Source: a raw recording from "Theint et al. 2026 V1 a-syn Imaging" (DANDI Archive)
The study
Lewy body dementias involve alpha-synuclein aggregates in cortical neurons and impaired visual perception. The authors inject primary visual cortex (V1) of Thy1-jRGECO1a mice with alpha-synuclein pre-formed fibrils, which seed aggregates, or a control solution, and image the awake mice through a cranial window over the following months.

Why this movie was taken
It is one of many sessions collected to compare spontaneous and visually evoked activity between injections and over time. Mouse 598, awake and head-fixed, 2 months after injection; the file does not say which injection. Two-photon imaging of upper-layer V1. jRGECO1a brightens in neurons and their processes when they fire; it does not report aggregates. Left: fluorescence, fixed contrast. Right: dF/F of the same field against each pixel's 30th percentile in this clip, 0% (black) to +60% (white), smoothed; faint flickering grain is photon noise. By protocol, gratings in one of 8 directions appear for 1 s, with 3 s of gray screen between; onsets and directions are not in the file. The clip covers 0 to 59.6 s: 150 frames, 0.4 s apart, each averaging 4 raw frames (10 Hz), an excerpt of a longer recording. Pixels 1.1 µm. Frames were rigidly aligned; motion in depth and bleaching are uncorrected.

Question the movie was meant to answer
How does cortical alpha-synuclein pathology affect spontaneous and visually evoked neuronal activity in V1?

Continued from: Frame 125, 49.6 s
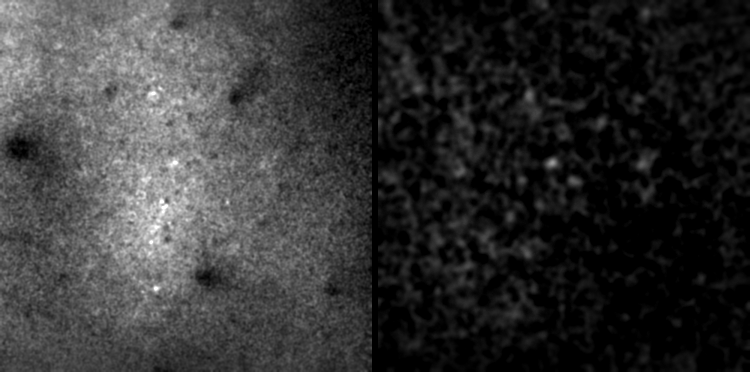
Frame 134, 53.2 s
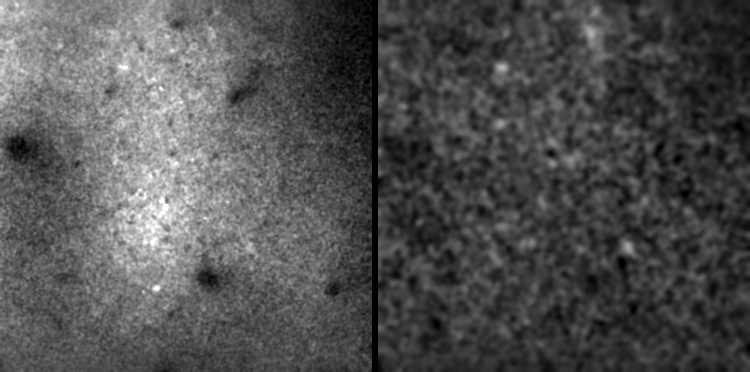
A regional rise comes first: at 50.0 s the neuropil is raised over the upper field, most on the left, but not at the lower right. A ring-shaped neuron near the top and one near the centre flare with it. The rise is a little late for the 4 s rhythm, so visual drive and spontaneous or arousal-related input could both contribute.

Single neurons then fire in sequence as it collapses. A lower-left neuron is brightest at 50.4 s, when the neuropil is below baseline almost everywhere, and leaves a weaker signal at 50.8 s. A cell beside the lower vessel flashes at 50.4 s. A central neuron grows over 50.4 and 50.8 s and is nearly gone by 51.2 s; it is the one that fired at 18.4 to 18.8 s. A neuron on the right, bright at 50.8 s and fainter at 51.2 s, also shows a fading tail. These courses of one to three frames fit short bursts reported by a fast indicator, without cells having to cross the plane.

A central pair appears at 52.8 s. By 53.2 s the neuropil is raised almost evenly, on the grating rhythm again, with only an upper-left soma, a patch near the top and a cell above the lower vessel standing out.

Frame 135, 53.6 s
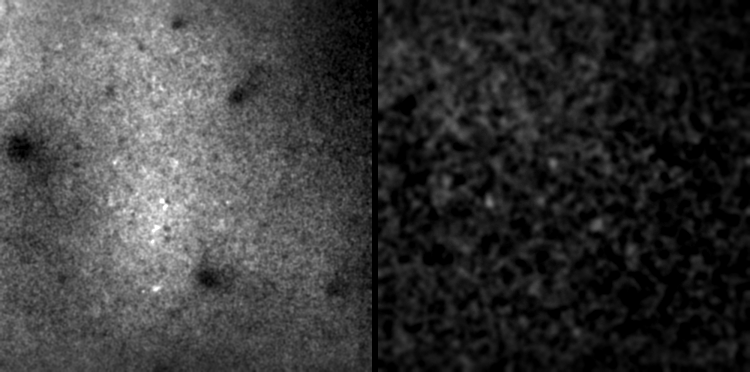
The shared response at 53.2 s subsides within 0.4 s. The neuropil falls to near or below baseline over most of the right and lower field, staying slightly raised toward the upper left, the pattern that has followed several earlier peaks on the 4 s grating rhythm. Loss of synchronous visual input, read out by a fast indicator, explains a drop of this speed. The anatomy keeps the same structure across it, so a tilt of the plane is not needed.

The upper-left soma that stood out at the peak loses its signal, as after a brief burst; it is the cell that flashed with the peak at 9.2 s. The neuron above and right of the lower vessel also drops sharply. A central soma, already faintly raised, persists and now stands out mainly because its surroundings have dimmed. Another soma below it and a small one on the left emerge weakly; they may have fired a few spikes, but neither shows a convincing burst.

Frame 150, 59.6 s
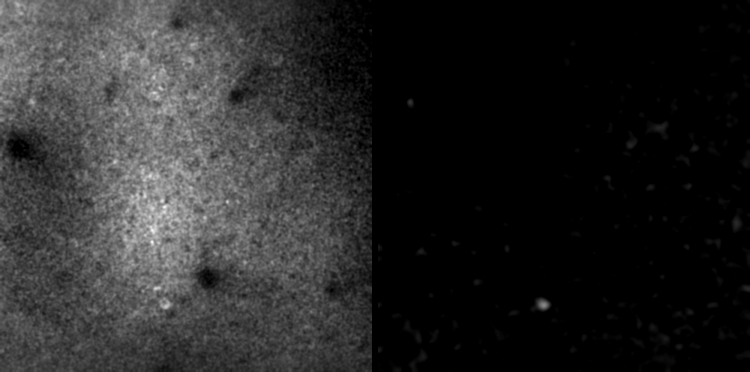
Neurons still fire sparsely, in sets that follow the grating cycle. The neuron by the upper vessel, which tends to fire between neuropil peaks, is bright at 54.4 s and faintly raised at 55.6 s. The last visually timed rise, at 57.2 s, is weak in the neuropil, yet an upper-left neuron is strongly active then. At 58.0 s the left neuron that followed earlier peaks and one at the top edge are the brightest cells, so somatic responses can remain strong when the shared signal is small.

A central ring-shaped neuron brightens at 57.6 s and remains raised at 58.4 s. A ring-shaped cell near the top, weakly raised at 55.6 s, becomes the brightest at 58.4 s, is fading at 58.8 s and is almost at baseline by 59.6 s. A lower-left neuron bright at 58.4 s follows a similar course, leaving a trace. All outlast the neuropil fall, so field-wide gain cannot explain them.

By 58.8 to 59.2 s the neuropil is far below baseline, and at 59.6 s it is still low, least on the right, as a ring-shaped soma left of the lower vessel fires. Without the injection identity, this clip cannot show an alpha-synuclein effect.

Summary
In upper-layer V1, neurons that spike take up calcium, which jRGECO1a reports as a fast rise and, in Thy1 mice, a half-decay of about 0.1–0.2 s (PMC6181368). The neuropil signal pools many dendrites and axons. Its main event is a rhythm: it rises across the field about every 4 s (near 1.2, 5, 9.2, 13.6, 17.2, 21.2, 24.8, 29.2, 33.2, 37.2, 41.2, 45.2, 50.0, 53.2 and 57.2 s), then dips below its running level about 1.2–1.6 s later. The average swing is about 16% of the fluorescence. The period equals one grating plus one gray interval, so shared visual drive is the best explanation.

Somata fire sparsely around it. One neuron near the top is clearly raised at or just after the peak in at least 8 of 15 cycles, with a bout of about 3 s at 41.2–44.0 s. A left and a lower-left corner neuron share that timing. Others fire between peaks, including a central ring-shaped neuron (4.0, 20.0, 31.6–32.0 and 40.0–40.8 s) and one by the upper vessel.

Vessel and ring-cell outlines change little through the swings, so movement in depth is at most a small contributor. One-frame losses of signal are compatible with this fast indicator.

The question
This movie does not answer how alpha-synuclein pathology affects V1 activity: the injection is unidentified and aggregates are not imaged. It does show that, 2 months after injection, this field still has activity timed like the gratings, in neuropil and in a minority of neurons. A black-screen session from another mouse shows no 4 s rhythm, whereas the same mouse's 1-month grating excerpt does and its 5-month excerpt shows no clear one. One excerpt per age cannot tell pathology from arousal, depth or signal quality.

Visual responses can be recognised by their period, but onset delay and direction tuning cannot be measured without stimulus times. An answer needs stimulus logs, running and pupil records, and many mice per group.

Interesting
1. Two sets of neurons alternate within the cycle, one with or just after the neuropil peak and one before it. I am confident of the locking, less of the cause. The second set may answer the end of a grating or be suppressed by it. Aligning trials to onset and direction would test this.

2. The neuropil dips below its running level after most peaks, unevenly across the field and most deeply at 46.4 s. Outlasting inhibition is my guess; blood absorbing more light, or a small stimulus-linked movement, could add to it. A calcium-insensitive fluorophore with running and pupil records would separate these.

3. A compact spot left of the lower vessel stays bright without a clear dF/F rise. It could be jRGECO1a accumulated in lysosomes, as seen in V1 neurons and Thy1 lines (PMC4846379, PMC6181368), lipofuscin, or a process with high resting calcium. Its persistence is fairly certain, its identity is not. Spectral imaging, then histology for LAMP1 and phosphorylated alpha-synuclein at the same site, would test this.

